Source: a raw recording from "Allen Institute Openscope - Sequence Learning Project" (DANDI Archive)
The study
Head-fixed mice on a running wheel passively watch three 2 s greyscale natural movie clips (A, B, C) while two-photon microscopy images visual cortical areas, before, during and after training on the fixed sequence A-B-C. It asks whether neurons come to predict a learned sequence.

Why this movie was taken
One of many routine recordings, not chosen for its content; it may be uneventful. Awake female mouse 677038, 116 days old (Cux2-CreERT2;Camk2a-tTA;Ai93), three earlier training sessions, 22 min into a random-order session. Anteromedial visual cortex (AM), 173 µm deep. GCaMP6f in upper-layer excitatory neurons brightens when a cell fires. Left: fluorescence. Right: same field as dF/F against each pixel's clip median, black 0%, white +41%; flickering speckle is noise. 142 frames, 0-59.26 s, about 0.42 s each (4 raw frames averaged), motion-corrected, smoothed; 1.2 µm pixels. Brief events are blurred and steady signal is removed on the right. Running speed 0 throughout. Onsets (s): A 2.7, 14.8, 20.8, 24.8-30.8 (four), 46.8-52.8 (four); B 0.7, 4.7, 8.8, 10.8, 16.8, 18.8, 34.8, 36.8, 40.8-44.8 (three); C 12.8, 22.8, 32.8, 54.8; grey 6.7, 38.8, 56.8, 58.8. B was on at 0 s.

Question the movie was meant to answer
Which cells, if any, change in brightness, when, and is there any relation to the clips or grey screen?

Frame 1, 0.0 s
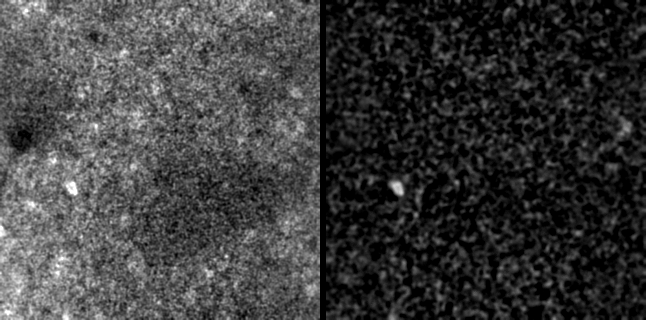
The tissue is layer 2/3 of the anteromedial visual area, a higher visual area where excitatory pyramidal cells combine input from primary visual cortex with local and feedback signals. When such a cell fires, calcium enters through voltage-gated channels and binds GCaMP6f, which brightens within tens to hundreds of milliseconds and fades over several hundred more as calcium is cleared. Fluorescence therefore reports recent spiking, most strongly bursts. Activity in this layer is typically sparse in other recordings. The experiment asks whether clips, their order or grey screens drive particular cells; here the order is random and the mouse is still, so locomotion cannot explain changes.

At this moment, with clip B already on, one compact, soma-sized source is clearly active: it stands out in raw fluorescence and is well above its own median in dF/F, so it is probably a neuron that has just fired. Its onset precedes the movie, so one frame cannot tie it to B. Weaker patches near the opposite side and at the lower edge may be other cells or neuropil, but barely exceed noise. Most of the population is quiet within a diffuse neuropil glow. The round dark gap is probably a blood vessel, and the broad dim region perhaps the shadow of a vessel above.

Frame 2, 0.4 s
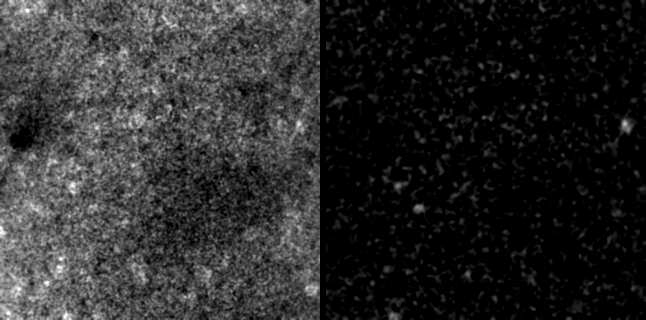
The neuron that was active at the start has largely stopped signalling. Its dF/F falls to a faint remnant, a little under half, at the same place within one frame, as expected if a brief burst ended and calcium was pumped out, since GCaMP6f decays over a few hundred milliseconds. Other sources are active instead, with nothing to show that activity spread to them. A small spot about 35 µm away now rises modestly above the speckle, and the weak patch near the opposite edge is stronger and also visible in raw fluorescence, so it is more likely a real cell or process than noise. The lower-edge source persists faintly.

The diffuse signal is also lower across the field, but it drops by the same amount over dim and bright tissue alike. That fits stray light from the screen better than a fall in neuropil activity, which should scale with local indicator, or a change of focus. Late in B the same dimming occurs in other recordings from this dataset, including one from another mouse. These changes fall close to the next B onset at 0.7 s, so the cells' activity cannot yet be assigned to the stimulus.

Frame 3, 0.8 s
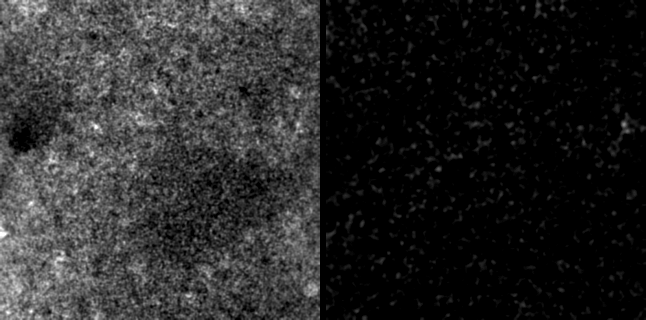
The population has fallen nearly silent, with no cell now standing clearly above its own median. The neuron that was active at the start has lost even its faint remnant, as continuing calcium clearance would predict. The lower-edge source is also gone, and the source near the opposite edge has decayed to a weak, broken patch, so any firing there was probably brief. The small spot 35 µm from the first neuron lasted only one frame, so it is a weak candidate for a second active cell.

Clip B has just restarted, but no cell shows a clear onset response. This is weak evidence against one, because cortical latency plus GCaMP6f's rise time leave little time for a signal to build. The diffuse glow stays low over the tissue and around the vessel alike, so the darker vessel does not show that the cells left the focal plane. A few somata remain bright in raw fluorescence without a dF/F rise, which suggests steady indicator or resting calcium rather than new spiking.

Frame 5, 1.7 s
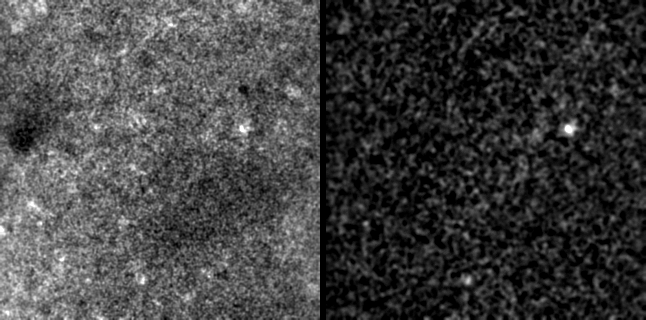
One neuron fires about 1 s into clip B, after the near silence at 0.8 s. This compact, soma-sized source lies about 50 µm from the small dark spot, probably a vessel. It is at noise level at 1.3 s, then jumps to the top of the dF/F scale at 1.7 s and stands out in raw fluorescence too. Such a steep rise in one cell suggests a burst with rapid calcium entry. A weaker soma low in the field, not the source seen at the lower edge earlier, brightens alongside it, while a third, an outlying cell near the far edge, rises mainly at 1.3 s and has partly faded.

The delay is long for a clip-onset response. The cell may prefer a later scene in B or be firing spontaneously; later B repeats will help test this.

The diffuse glow also recovered by 1.3 s, by the same amount over dim and bright tissue, so it probably follows light from the screen as B plays rather than neuropil input. A uniform change of that kind cannot produce a strong rise confined to one soma.

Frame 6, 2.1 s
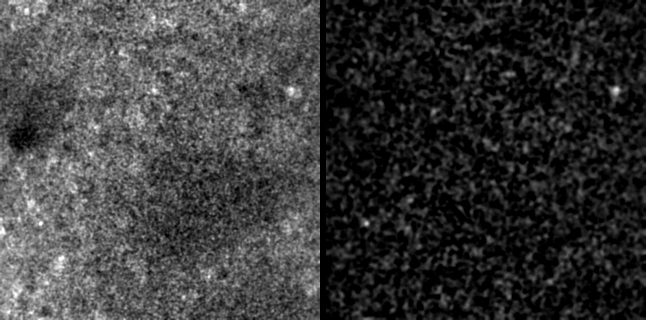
The neuron that lit up at 1.7 s has mostly stopped firing, and a different cell now gives the strongest signal. The first neuron falls from the top of the dF/F scale to a weak remnant, about a fifth of its rise, that is easily lost in the speckle. Calcium clearance alone can do this within one frame: half-decay after visual responses averages about 0.14 s in a Thy1-GCaMP6f line and 0.35 s with viral GCaMP6f [PMC4177405]. The drop therefore does not require the cell to have left the focal plane. The weaker soma low in the field fades too.

The strongest signal now comes from the outlying neuron beyond the small presumed vessel, already visible at 1.3 s, which rises moderately again; a smaller spot on the opposite side also appears. Both are probably modest firing. The outlying neuron has thus brightened about 0.6 and 1.4 s into the same B clip, before A starts, so only recurrence in later B repeats would support tuning.

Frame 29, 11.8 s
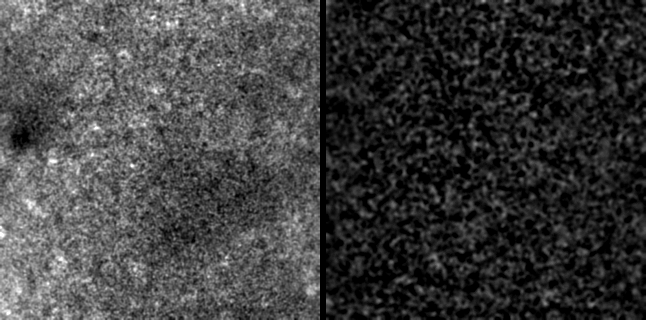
A neuronal process or elongated soma near the upper edge fires as the screen turns grey, and the population is quiet again by 11.8 s. This source is at noise level at 6.3 s, saturates dF/F at 6.7 s, stays bright at 7.1 s and fades by 8.0 s, a fast rise and decline that fits calcium entry and clearance. Grey began at 6.7 s, so the frame cannot separate the end of B from the change to grey.

The neuron that brightened at 1.7 s is silent at matched times in the B clips that follow, including 9.7 and 11.8 s. Reliable tuning to that scene is therefore less likely, though cortical responses often vary between trials. The outlying neuron seen at 1.3 and 2.1 s brightens again at 3.4 s in A, 7.6 s in grey and 11.3 s, about 0.5 s into B, always in the same place. It is a real recurring source, and spontaneous firing fits better than tuning to B.

The whole field dims around 10.5 s, late in B, and recovers by 11.3 s, early in the next B. The change follows the clip and is as large in dim as in bright tissue, so it is probably screen light and says nothing about the cells.

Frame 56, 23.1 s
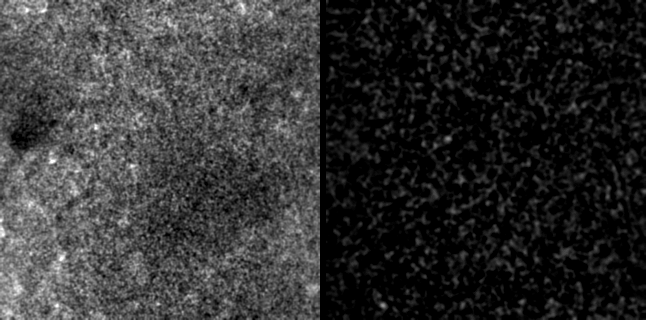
Several neurons fire together about 1.5 s into clip C, after which activity is again mostly single and brief. At 14.3 s five sources rise in the same frame: a soma just above the large vessel, one beside the broad dim region, two near the far edge and one at the upper edge. They are spread over about 380 µm and come from silence. The soma above the vessel saturates dF/F, keeps about two thirds of its rise at 14.7 s and a quarter at 15.1 s, as calcium clearance predicts. The surrounding cells do not change, which argues against movement. Shared input from a scene in C or a spontaneous network event could recruit them; one occurrence cannot tell.

The soma low in the field that glimmered at 1.7 s flickers again at 17.2 s, about 0.4 s into B this time against 1.0 s before.

At 22.7 s another soma beside the broad dim region rises steeply for one frame as A gives way to C at 22.8 s, so its firing cannot be assigned to either. A weak source at the lower edge is active around the same time. The field-wide dimming at 22.3 s comes late in A and probably reflects screen light, not reduced neuropil activity.

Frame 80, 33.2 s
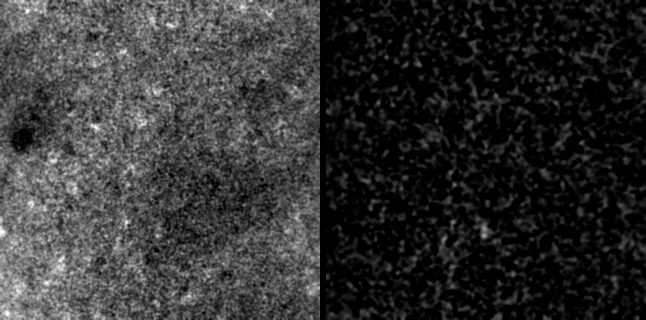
Two brief bouts of joint firing punctuate the run of four A clips. At 26.1 s, about 1.3 s into the first A, a soma near the small vessel saturates dF/F; at 26.5 s it is decaying while five others, scattered across the field, brighten for one frame. The first soma fires again, more weakly, at 27.7 s, about 0.9 s into the second A, but not in the third or fourth. That is a hint of tuning to a mid-A scene, equally open to chance.

At 31.9 s, about 1.1 s into the fourth A, two compact sources rise steeply, one higher above the large vessel and one beside the broad dim region, along with the soma just above the vessel and a weak patch at its edge. The dim-region cell and the soma just above the vessel also fired together at 14.3 s in C. Their second coincidence suggests common input or membership of one ensemble, and since the clips differed it does not favour A.

A different source appears at 32.8 s as C begins and weakens at 33.2 s. It lies about 150 µm from the cell that fired at the 22.8 s A-to-C change, so that change did not recruit the same neuron. The outlying neuron also brightens at 24.0 s in C and 29.8 s in A, so it follows no single clip.

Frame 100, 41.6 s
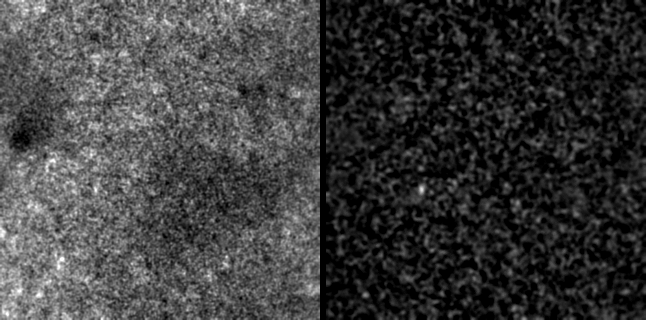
One neuron fires a strong burst during the grey screen, when no movie scene is driving the retina. This soma, in the tissue below the large vessel, is at noise level at 39.5 s and saturates dF/F at 39.9 s, about 1.1 s after grey onset. It stays bright at 40.3 s, weakens slightly at 40.8 s, keeps about a fifth of its rise at 41.2 s and is gone by 41.6 s. The fast rise, three-frame plateau and final fall fit sustained firing followed by calcium clearance. One-frame flashes elsewhere are probably shorter bursts, since a few spikes would fade within about one frame.

The long delay argues against a simple response to the screen turning grey. Spontaneous firing is probable, while a signal about the missing clip cannot be tested from one trial.

Earlier, at 36.6 s, four sources on the side away from the large vessel brighten in one frame, about 1.8 s into B. One, at the far edge, also fired in the 14.3 s bout. It fires again at 40.8 and 41.2 s as B begins, joined for one frame by a cell above the vessel that was active at 26.5 s in A. Their firing under different clips makes a B-specific response less likely. At 41.6 s only one small, faint source remains.

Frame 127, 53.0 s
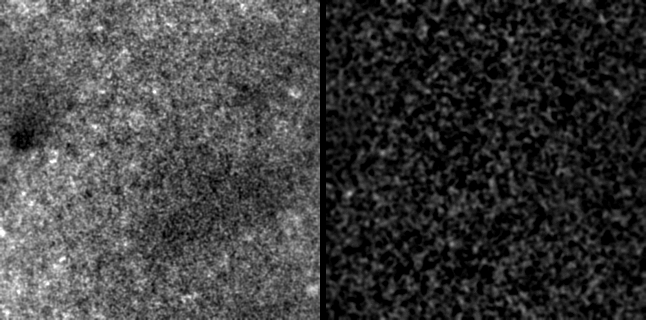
One neuron fires a strong burst in the middle of the second of four consecutive A clips, and the population then falls nearly silent. This soma, low in the field, is near noise level at 49.6 s and saturates dF/F at 50.0 s, about 1.2 s after A began at 48.8 s, so the next A onset at 50.8 s did not start it. It stays saturated through 50.9 s, is smaller and dimmer at 51.3 s and is gone by 51.7 s, which fits sustained firing for about a second followed by calcium clearance. It is the soma that rose weakly at 1.7 and 17.2 s in B, and it stays silent at the matching time in the first and third A. Its strongest burst is therefore not a reliable response to that scene.

A different, elongated source above the large vessel brightens for one frame at 51.7 s, about 0.9 s into A, and is probably real. It is not among the cells that fired together at 31.9 s, so a shared delay after A onset does not mean a shared neuron.

The diffuse glow is lowest around 52.1 s, late in A, and recovers by 53.0 s as A restarts. This is probably screen light. The silence therefore seems real at this sensitivity, but such sparse firing gives no evidence that A suppresses the cells.

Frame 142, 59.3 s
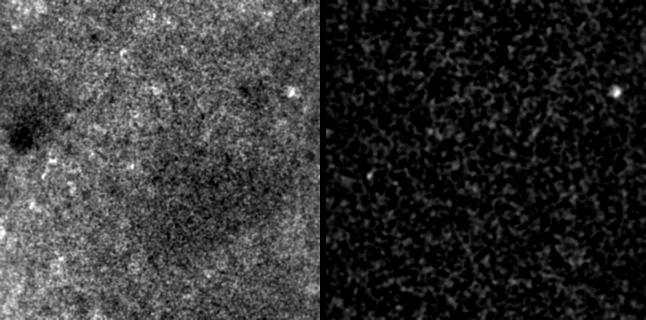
Three neurons brighten within about two seconds of continuous grey screen, so AM stays sparsely active without a movie scene. The population is quiet at 57.2 s, then at 57.6 s a soma below the large vessel saturates dF/F about 0.8 s after grey onset. It lies about 58 µm from the cell that burst at 39.9 s, so it is a different neuron. The two grey periods recruited different cells at similar delays, which gives no repeated response in any one cell.

A second neuron rises at 58.0 s, is strongest at 58.4 s and is nearly lost by 58.8 s, as fast clearance after a short burst allows. Meanwhile the first cell sinks close to noise at 58.4 s and partly returns at 58.8 s, probably a second, smaller burst. The rest of the tissue shows no matching change, so cells swapping in and out of focus is not needed to explain this.

The outlying neuron beyond the small vessel, the one active at 1.3, 2.1 and 11.3 s, also brightens at 57.6 and 58.8 s and is strongest at 59.3 s. It has now fired in A, B, C and grey, which rules out a preference for B alone. No reliable clip tuning is established.

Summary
Layer 2/3 pyramidal neurons in AM combine visual and local input and fire sparsely; calcium entry during spiking brightens GCaMP6f, which fades as calcium is cleared. Over this minute most cells stayed quiet while single neurons flared for one to four frames. The strongest bursts came from different somata at 14.3–14.7 s (C), 26.1 s (A), 39.9–40.8 s (grey) and 50.0–51.3 s (A, about 1.2 s after onset). An elongated source fired at 6.7–7.1 s as grey began. An outlying neuron brightened about a dozen times, across A, B, C and grey.

Firing was also clustered. Four to five sources brightened in the same frame at 14.3, 26.5, 31.9 and 36.6 s, more often than expected if each cell fired independently. Two of them fired together twice, at 14.3 s in C and 31.9 s in A.

The field-wide glow rose and fell with every clip, equally in dim and bright tissue. It is probably light from the screen and not neuropil activity. No focus change shared across the tissue was detectable, so the one-frame flashes are better read as short bursts.

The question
Partly answered. Individual neurons clearly change brightness, but no cell has a reliable relation to a clip or to grey. The low neuron fired strongly in only one of eleven A presentations, and its two weaker rises fell in B at different delays. The neuron bright at 1.7 s in B was silent in the later B clips. The soma near the small vessel fired about 1.3 and 0.9 s into two successive A clips, but not in the other nine. The bursts at 39.9 and 57.6 s, about 1 s after grey onset, came from different cells 58 µm apart.

The only clip-locked signal is the diffuse glow: it peaks about 0.4–0.9 s into B, falls through A, peaks early in C and stays nearly level in grey. The same pattern appears in other recordings of these clips, including one from another mouse. Few repeats and response variability leave weak tuning or prediction untested.

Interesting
1. The low neuron gave two weak rises and one burst of about a second. It may occasionally enter a high-firing state set by local network input. I am confident in the burst and fairly confident in the weak rises, which stand above their local surroundings. Full-rate recordings with spike inference over the whole session would test this.

2. Separated neurons fired in the same frame on four occasions, and one pair did so twice under different clips. They could share input, perhaps as members of an ensemble recruited by internal events rather than a scene. I am fairly confident that firing was clustered and have low confidence in the pair, whose repeat could be chance. Mice of this Cux2/Ai93 genotype occasionally show epileptiform events (1 of 7) [PMC5604087]. Those recur more often than once in ten seconds, unlike these four scattered bouts. Pairwise correlations over many minutes, compared with time-shuffled traces, would test it.

3. The clip-locked glow could be mistaken for a population response to B. Interference of stimulation light with two-photon detection is a known problem [PMC9041195]. I am confident the glow follows the clips and fairly confident it is screen light; a true neuropil response should scale with local indicator. Recording with the laser off or the screen covered would decide, and subtracting each cell's local background removes it.

